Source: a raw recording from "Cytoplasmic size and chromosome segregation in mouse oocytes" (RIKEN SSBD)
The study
The authors artificially decrease or enlarge the cytoplasm of mouse oocytes, film controls alongside, and examine the spindle and chromosomes during meiosis I.

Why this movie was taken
It is one of many recordings in a collection made to compare oocytes of different cytoplasmic size. Whether this oocyte was halved, doubled or a control was not recorded, nor was its stage at the first frame. It was not chosen for what it shows and may be uneventful. Left: confocal fluorescence, a maximum projection of 11 planes 4 µm apart, so depth is lost and objects at different heights overlap. The archive names no markers; green (EGFP) is probably spindle microtubules and magenta (mCherry) probably chromosomes, both inferred. Right: transmitted light, middle plane only. Scale 0.119 µm per pixel, field 53 µm; 162 frames about 5.17 min apart, 0 to 832 min. Forty frames are missing and black. Whole-field jumps are probably the microscope re-centring. Images are smoothed (gamma 0.8), with one fixed contrast per channel, so a weak channel can show mostly background; bleaching is uncorrected.

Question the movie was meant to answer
How do the spindle and chromosomes behave over time in meiosis I, and does this depend on cytoplasmic size?

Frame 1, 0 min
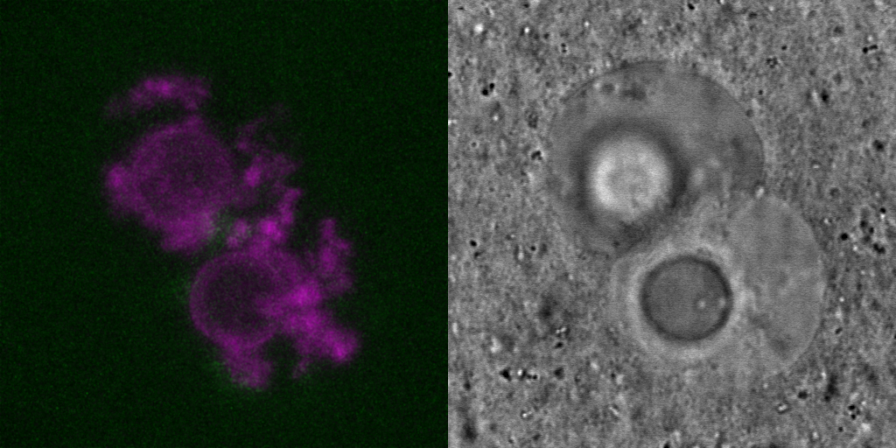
This is the interior of a mouse oocyte, whose nucleus, the germinal vesicle, normally waits in prophase I with its homologous chromosomes paired. When CDK1 becomes active, the nuclear envelope breaks down and microtubule-organizing centres, without centrioles, build a spindle. The spindle aligns the paired chromosomes, moves to the cortex and divides very unequally, expelling a small polar body. Cytoplasmic size could matter because it sets the supply of spindle components and dilutes the checkpoint signal sent by unattached chromosomes.

Meiosis has not visibly resumed: smooth outlines in transmitted light indicate intact envelopes. Unusually, two germinal vesicles, each about 25 µm across, press together within granular cytoplasm, with no plasma membrane visible between them. This suggests two oocytes fused with both nuclei kept, so both chromosome number and cytoplasm may be doubled; the cell edge lies outside the field, so volume cannot be checked. Each nucleus holds one large nucleolus, the two at different heights. The probable chromosome marker rims both nucleoli and forms clumps beyond them, consistent with the condensed, surrounded-nucleolus chromatin of fully grown oocytes. The probable microtubule signal shows only faint patches beside the envelopes, possibly organizing centres, and no spindle.

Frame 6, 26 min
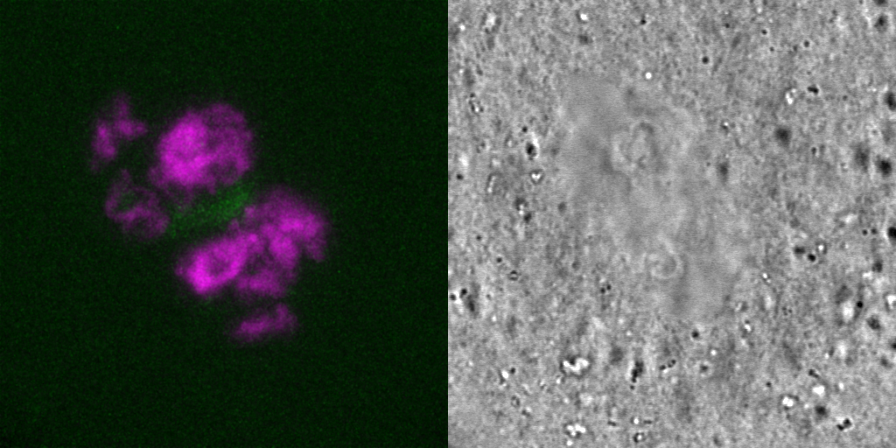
Both germinal vesicles break down almost together, so meiosis I has resumed. Their envelopes are still smooth at 16 min. By 21 min the sharp borders are lost and the nucleoli have shrunk from about 10 to 8 µm. By 26 min only small curled remnants are left, in a pale area that the cytoplasmic granules have not yet filled. Such synchrony is what one shared cytoplasm would give, with active CDK1 reaching both nuclei, and it strengthens the reading of a fused oocyte. CDK1 is known to loosen the lamina and pores and stop ribosomal RNA synthesis, which probably explains why the nucleoli disassemble in the same few minutes.

As the nucleoli dissolve, the chromatin shells around them collapse inward into brighter, compact masses, with several clumps still scattered. The probable microtubule signal strengthens into a diffuse band between the two chromosome groups, perhaps organizing centres from both envelopes nucleating in common. It has no poles yet, so whether one spindle or two will form remains open.

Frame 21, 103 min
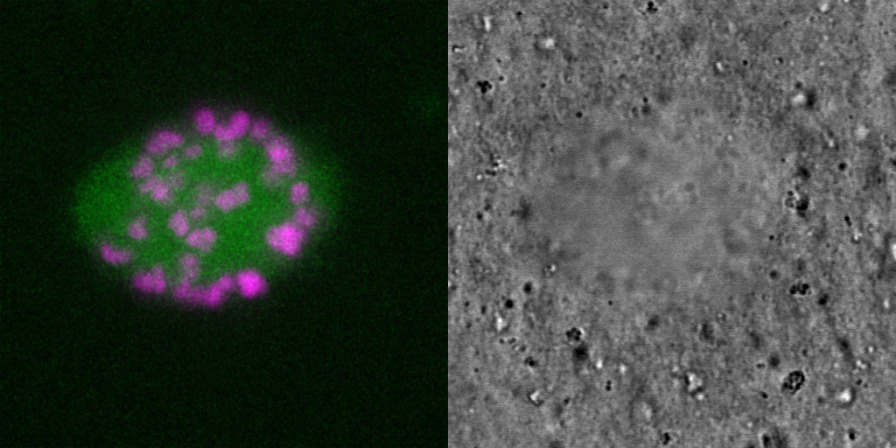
The oocyte merges its two chromosome sets onto one shared microtubule mass, so a single spindle is forming. At first the chromatin draws together, its span shrinking from about 33 to 17 µm by 52 min while it condenses into thick clumps, still in two groups around weak microtubule signal. Between 52 and 78 min the microtubule mass strengthens sharply and the groups open into separate chromosomes. In normal mouse oocytes, rising CDK1 activity and Ran-GTP around chromosomes drive such growth, and the microtubule ball carries chromosomes outward on its surface; that probably happens here.

By 103 min the mass is an ellipsoid of roughly 31 by 20 µm, with chromosomes spread over it and its blunt ends extending past them. This suggests an emerging bipolar axis, but no focused poles or metaphase plate. Its interior excludes cytoplasmic granules, leaving a clear zone. Roughly 40 chromosome spots now separate, about twice the number seen at this stage in one-nucleus oocytes of the same collection, which have 20 bivalents. This supports a doubled set, although overlap hides some bodies and a stretched bivalent can show as two spots.

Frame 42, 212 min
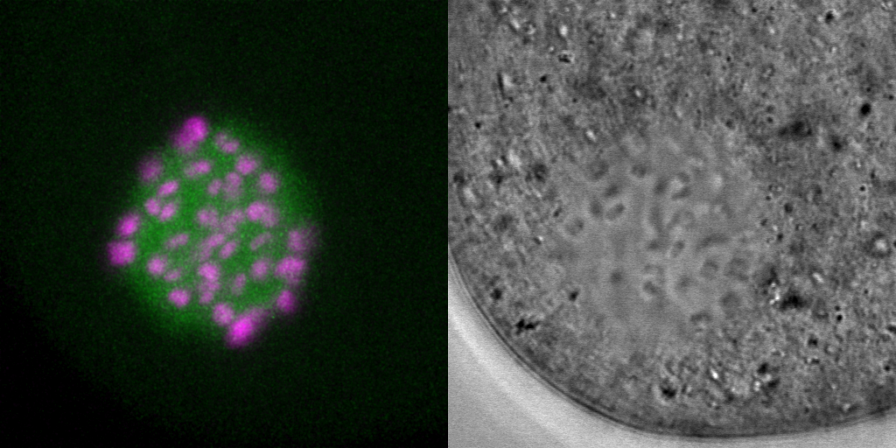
The oocyte is aligning its chromosomes on one shared bipolar spindle, a process still in prometaphase. Until 155 min chromosomes are scattered over the microtubule mass. By 176 min many are slender rods lying parallel to its long axis, as expected of bivalents whose homologous kinetochores are being pulled toward opposite poles. Two chromosomes still lie toward one end; by 196 min no such outliers are evident, probably because they have congressed.

By 212 min the rods look shorter and the chromosomes form a disc about 24 µm across, with little spindle beyond it. Many are sharp in the single transmitted-light plane, so they share a similar depth: the spindle has probably tilted toward the viewer, exposing a broad plate nearly face-on, rather than shortened. About 35 bodies are now countable, strengthening the case for a doubled set.

The cell edge has come within about 11 µm of the spindle, possibly early migration, although cell rolling could contribute. No homologues have visibly separated.

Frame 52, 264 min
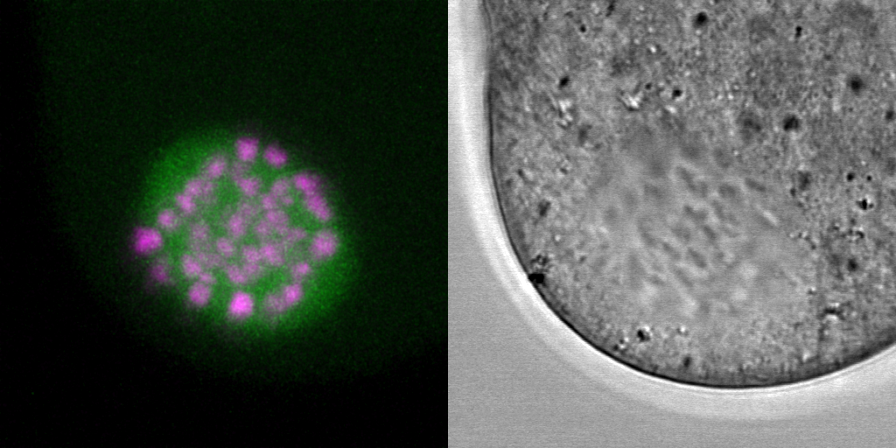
The oocyte holds its chromosomes on the single shared spindle without starting anaphase, about four hours after its nuclear envelopes broke down. In normal mouse oocytes meiosis I usually lasts longer, so this is no sign of arrest; unfinished alignment or an unsatisfied checkpoint could account for it.

Roughly 35 to 40 bodies remain spread through a broad disc, including its centre, and no two sets move apart. By 248 to 264 min microtubules show more clearly beyond two opposite sides of the disc, whose narrower dimension has become about 21 µm. Many bivalents look like short parallel rods along that same direction in transmitted light. This supports the earlier tilt reading: the spindle has probably rotated partly back toward the image plane, with bivalents aligned along its axis. Poles are still not resolved.

The gap between chromosomes and cell edge narrows from about 12 to 8 µm, perhaps slow migration, but the edge's changing curvature leaves cell rolling or a focus shift equally possible.

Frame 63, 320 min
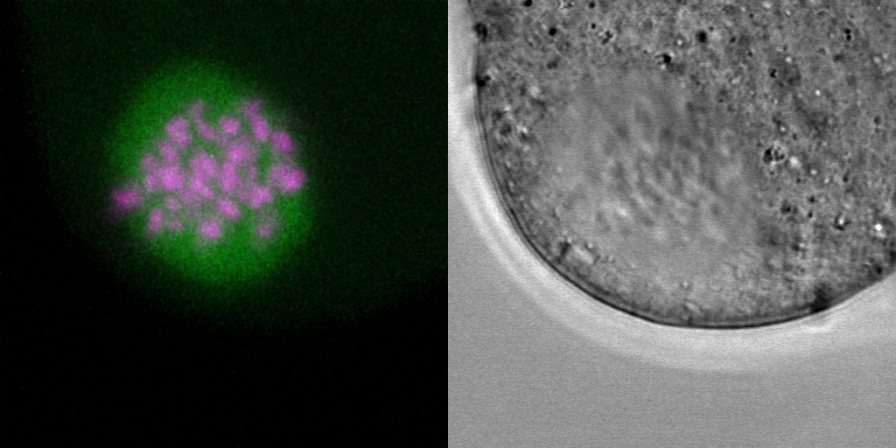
The oocyte is still in prometaphase or early metaphase, about five hours after envelope breakdown. The bivalents share one spindle and no homologue sets move apart. Until 300 min they remain in a broad disc about 21 to 24 µm across, shifting modestly relative to one another. By 320 min the disc is only about 17 µm deep but still about 23 µm wide, and broad microtubule caps extend beyond its two flatter faces.

The spindle has probably rotated further toward the image plane, showing the plate more obliquely, since the narrowing comes within 20 minutes and more spindle appears at both ends. Real tightening of alignment may contribute. Both ends look blunt, which could mean unfocused poles, but tilt and projection could produce the same look.

The spindle as a whole stays close to the cortex, its nearest edge roughly 5 to 7 µm away. The gap from chromosomes to cell edge at one spindle end widens from about 7 to 10 µm, but only because the plate has narrowed in that direction. Bodies overlap more, so the lower apparent count does not mean chromosomes were lost.

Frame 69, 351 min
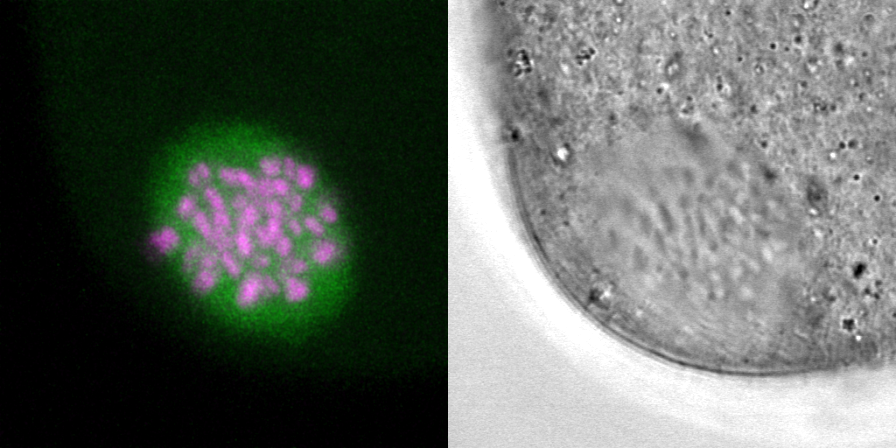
The oocyte still holds its bivalents on the one shared spindle without entering anaphase, about 5.5 hours after envelope breakdown. By 326 min most chromosomes form an oblique band about 13 µm deep, with broad microtubule caps on both sides. From 336 min they spread again, reaching about 18 by 23 µm by 351 min, when the caps look shorter. This reversal makes the 320 min narrowing a poor sign of lasting alignment: the spindle probably rocked toward edge-on and tipped back, though loosening of the plate could contribute. Many bivalents now show as parallel rods, probably stretched between opposite poles, and no homologue sets separate.

One chromosome body stays a few micrometres outside the rest at the spindle's side throughout. It lies nearly in line with the plate rather than toward a pole, so it may be a peripheral bivalent or one that is poorly attached; only the latter would prolong checkpoint signalling.

The spindle does not lengthen, but it lies closer to the cortex: its centre is about 16 µm from the cell edge by 351 min, against about 23 µm at 212 min, and its nearest side is only 4 to 5 µm away. That is what slow migration would give, although cell rolling or a focus shift could contribute.

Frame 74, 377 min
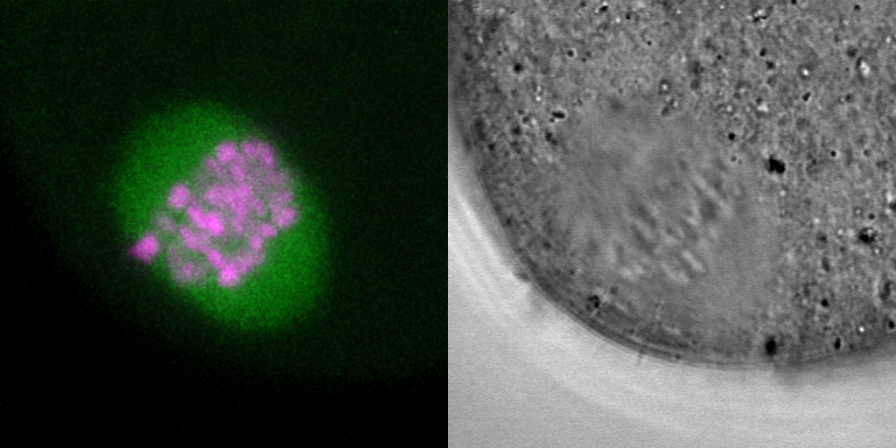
The oocyte still has its bivalents together on one bipolar spindle and has not entered anaphase, nearly six hours after envelope breakdown. They remain spread until 362 min, but by 377 min they form an oblique band about 12 µm deep and 19 µm wide, with microtubule caps reaching roughly 10 µm beyond both faces. The spindle has probably rocked back toward the image plane, as at 326 min, since both caps emerge as the band narrows; some real tightening may add to this. Even in this view the plate is deep, so alignment looks loose, though residual tilt would exaggerate its depth.

The outlying chromosome body stays near the plate's end and within its depth, supporting a peripheral bivalent rather than one at a pole, although its attachment remains unknown.

The spindle now lies roughly parallel to the nearest cell edge, with its side only 4 to 5 µm from it and the nearest chromosomes about 7 µm away. It has therefore reached the cortex side-on, whereas in normal mouse oocytes the spindle usually migrates pole-first; published accounts disagree on whether some meiosis I spindles lie parallel before anaphase (PMC6168559).

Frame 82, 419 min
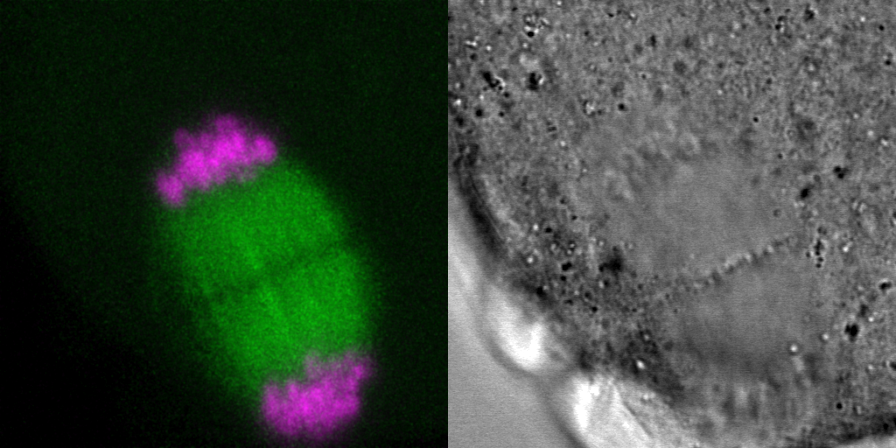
The oocyte enters anaphase I, about 6.4 hours after envelope breakdown. From 393 to 403 min the bivalents stay in a band roughly 10 µm deep, so alignment held before the trigger. By 408 min two parallel chromosome sets lie about 16 µm apart, widening to 27 µm by 413 min and 31 µm by 419 min. Such speed fits abrupt separase cleavage of arm cohesin once APC/C was activated. At 408 min the microtubule array has already lengthened from about 27 to 34 µm, caps remain beyond both sets and signal is weakest between them. By 413 min the chromosomes have reached the spindle's ends and microtubules fill the space between, so poleward movement and spindle elongation run together.

No body lags between the sets, so the outlier was probably a peripheral, attached bivalent; correct segregation cannot be judged from this.

From 413 min a thin gap in microtubule signal crosses the midzone, matching a beaded line in transmitted light at 419 min, probably packed antiparallel overlaps excluding the marker. The cortex beside it, smooth at 408 min, bulges by 413 min into two blebs flanking a cleft, suggesting furrow onset. The spindle lies alongside the cortex rather than end-on, so an unusually large polar body is possible.

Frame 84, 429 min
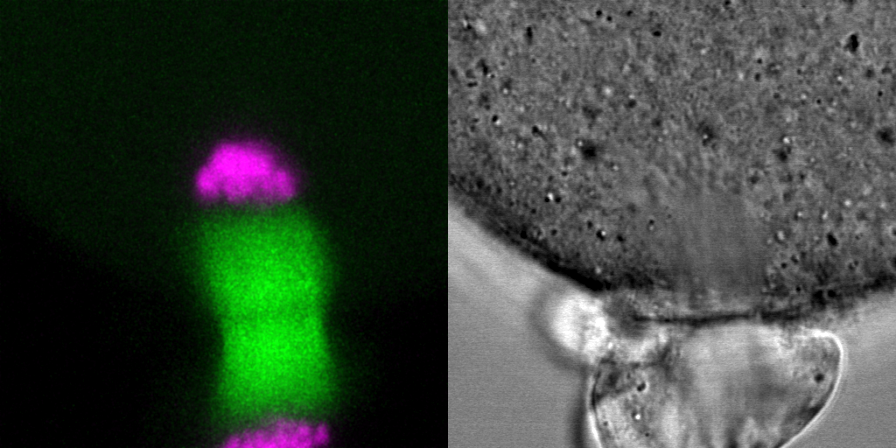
The oocyte is extruding its first polar body, as cytokinesis closes around the spindle midzone. At 419 min the spindle still lay obliquely along the cortex. By 424 min a protrusion holds the outer homologue set, and its base lies about 7 µm outward of the midzone. By 429 min base and midzone coincide, and the spindle crosses the cortex end-on with half outside. Rotation coupled to one-sided cortical ingression, known from meiosis II, could explain this; cell rolling may contribute.

The midzone stays about 19 µm wide to 424 min, then narrows to about 13 µm within five minutes, probably squeezed by an actomyosin ring guided by central-spindle signals. Squeezing would also pack microtubules more densely, fitting their stronger signal. Separation has slowed to roughly 32 µm, although the outer set is now cut off by the field. The retained set compacts into a smoother mass.

The protrusion is about 30 µm wide, so a large polar body remains likely. Microtubules still pass through its neck, so abscission is not shown.

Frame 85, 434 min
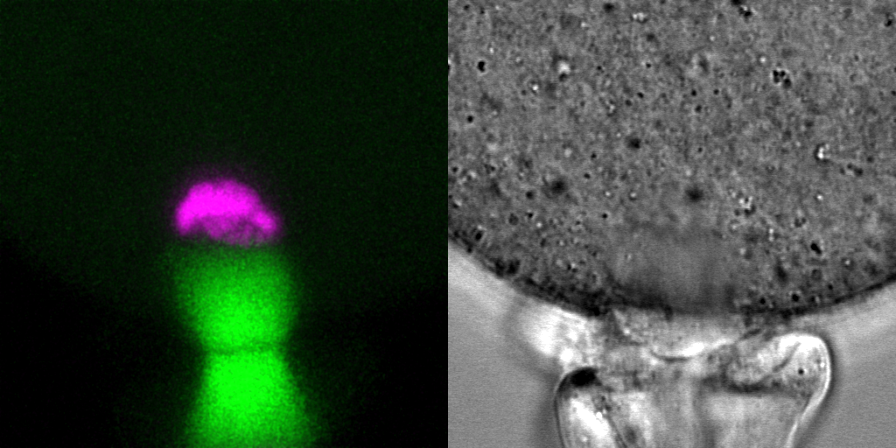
The oocyte is tightening its cytokinetic neck around the spindle. The midzone narrows from about 13 to 9.5 µm in five minutes, turning the microtubule array into an hourglass. Its signal strengthens toward the waist and fades toward the retained chromosomes, as expected if central-spindle microtubules are squeezed and bundled while those nearer the chromosomes are lost. The midzone gap sharpens into a thin line, consistent with overlaps being aligned and compacted.

The retained homologue set stays about 16 µm from the midzone, so this half of the spindle has stopped lengthening. The whole assembly has instead shifted outward: the midzone now lies about 4 µm beyond the oocyte's edge, within the neck, and the retained set is about 12 rather than 17 µm from that edge. Outward cytoplasmic pressure or membrane remodelling at the neck could contribute.

The retained chromosomes form an arched cap, concave toward the midzone. The granule-poor protrusion remains over 30 µm wide. Microtubules still cross the neck, so abscission is incomplete.

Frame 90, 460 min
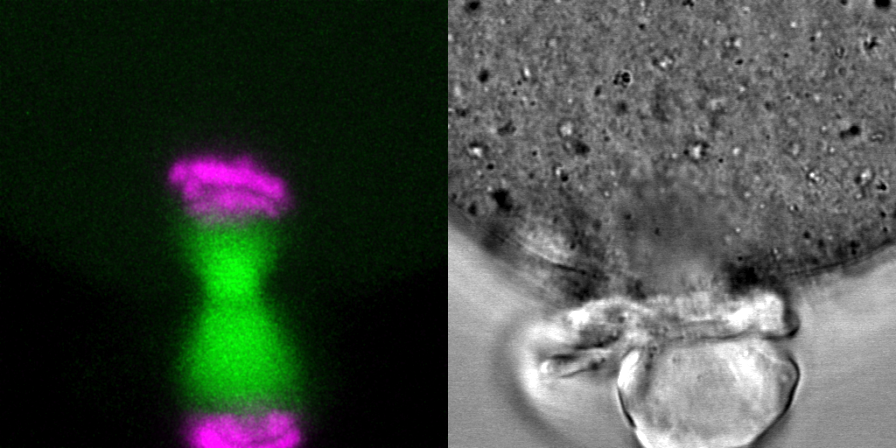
The oocyte keeps closing the neck around its central spindle, but more and more slowly: the waist narrows from about 8.5 to 7 µm by 445 min and only to about 6 µm by 460 min. The ring is probably now working against a tightly packed microtubule bundle. The array's brightest part moves to the waist, while the outer half widens and dims, suggesting that its microtubules are spreading or being lost. The midzone gap becomes shallower and by 460 min lies about 1.5 µm outward of the narrowest point, so ring and overlap zone may have slipped slightly apart, though tilt could also blur the gap.

The outer homologue set is back in view from 450 min. It is about 14 µm wide, like the retained one, with no chromatin lagging between them. The retained cap flattens into a double-layered band, perhaps a disc or ring seen obliquely.

The protrusion's lobes keep changing shape, suggesting a weakly supported cortex. By 460 min a rounded compartment about 22 µm wide lies beyond the neck, still a large polar body. Microtubules cross the neck, so abscission is incomplete.

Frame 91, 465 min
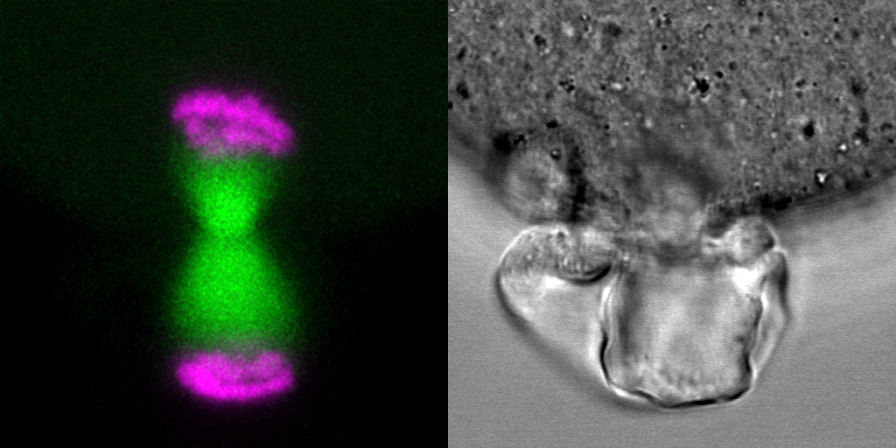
The oocyte is still holding a tight neck around a central spindle of fixed length. The waist hardly changes in these five minutes, from about 6.1 to 5.8 µm, and the microtubule array forms two cones meeting there. The homologue sets stay about 30 µm apart, so anaphase elongation has stopped and the ring now works mainly to compact the midzone bundle. Microtubules still fill the neck, so abscission is incomplete. A shallow dim band persists 1 to 2 µm outward of the narrowest point, which keeps open the idea that ring and overlap zone are slightly offset.

The outer set is now fully visible: a curved plate about 14 µm wide, similar in size to the retained set. Both have a dimmer middle, consistent with rings seen obliquely. Similar areas fit a roughly equal division, but cannot exclude unequal segregation of individual chromosomes.

The outer chromosomes reach the polar body's flattened far cortex, about 20 µm from the neck, so the spindle half spans the whole compartment. Flanking lobes and rounded blebs rearrange within five minutes, probably reflecting contractile pressure against weakly anchored membrane.

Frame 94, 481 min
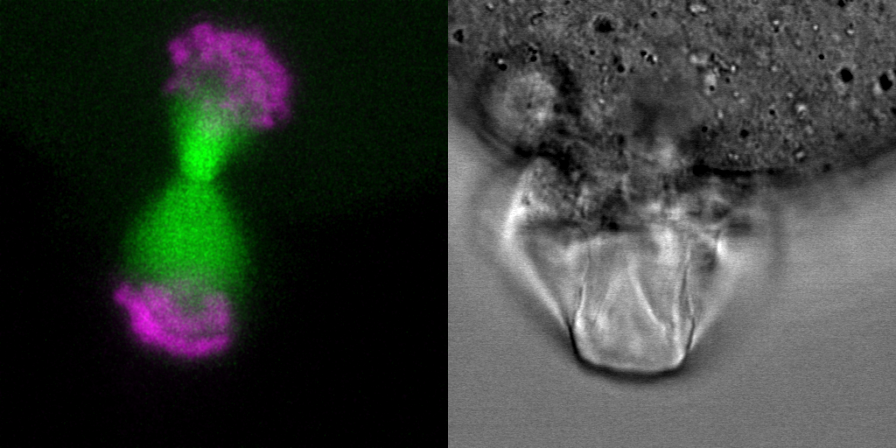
The oocyte is still closing the neck around a central spindle that no longer elongates. The waist narrows from about 5.5 to 3.5 µm in 16 minutes, while the homologue sets stay about 30 µm apart. Microtubules still cross the neck, so abscission is incomplete.

The two spindle halves now differ. On the oocyte side, the array shrinks to a narrow, bright cone, and microtubules nearest the retained chromosomes have probably been lost as the midzone bundle persists. In the polar body, it stays a broad, dimmer fan about 15 µm wide. Brightness drops abruptly at the waist, perhaps marking the forming midbody, though no overlap gap is resolved.

The retained set spreads from a compact band to a scalloped disc about 12 µm deep, with microtubules reaching its dimmer centre. It has probably tilted toward the viewer, supporting the earlier ring reading, although chromosome loosening could contribute. The polar body's far end narrows from about 18 to 14 µm as the flanking lobes taper, showing that its cortex is still being reshaped.

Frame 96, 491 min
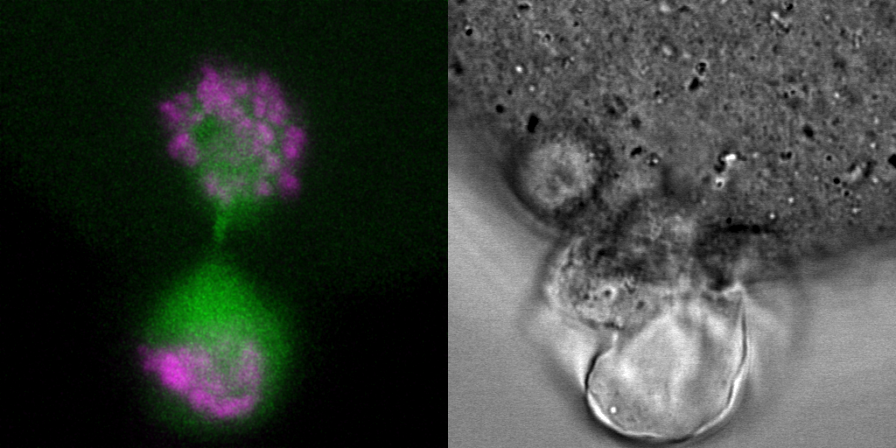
The oocyte has almost finished closing the neck, and its central spindle collapses between 486 and 491 min. At 486 min the bridge is still about 3 µm wide and bright. By 491 min only a thread about 1.3 µm wide and 5 µm long remains on the oocyte side, ending in a dim gap of 2 to 3 µm before the polar body. The gap could be a midbody whose dense overlap excludes the marker, or microtubules that have been lost or cut; membrane abscission cannot be judged from it.

The retained chromosomes open into a scalloped disc about 17 µm across, with separate bodies around weak, diffuse microtubules. Tilt exposes the disc, but the clearer gaps suggest real loosening, perhaps early rearrangement for meiosis II, although no new spindle is evident. The polar-body set stays more compact beneath a broad microtubule signal, some of it possibly unpolymerized marker. The sets remain about 29 µm apart. The polar body rounds to about 19 µm wide, consistent with relaxing cortical tension.

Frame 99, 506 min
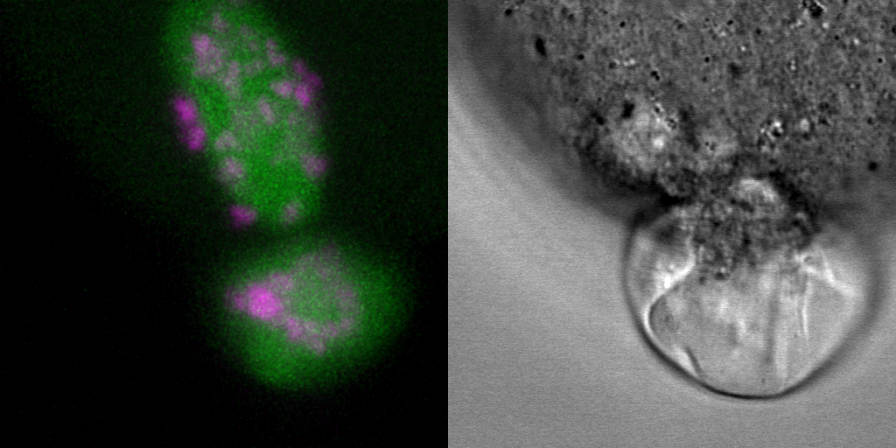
The oocyte goes straight into building its meiosis II spindle while the polar body's array falls apart. Around the retained chromosomes, microtubule signal strengthens from the weak patch at 491 min into a solid ellipsoid, about 16 µm wide and at least 27 µm long by 506 min, with one end beyond the field. Separate chromosomes spread over it without a plate, much as in early prometaphase I, so the earlier loosening was real rearrangement. In mouse oocytes CDK1 activity dips and recovers without a nucleus reforming, which probably permits this renewed chromatin-driven growth.

The bridge thread is gone by 496 min, so microtubule continuity is lost; membrane abscission remains unproven. The polar body's cone blunts by 501 min as signal spreads through its cytoplasm, suggesting depolymerization. Its chromosomes stay largely clumped in a ring, now about 9 rather than 15 µm from the neck, and the compartment becomes broader. Loss of the spindle strut probably lets both relax, though tilt may contribute.

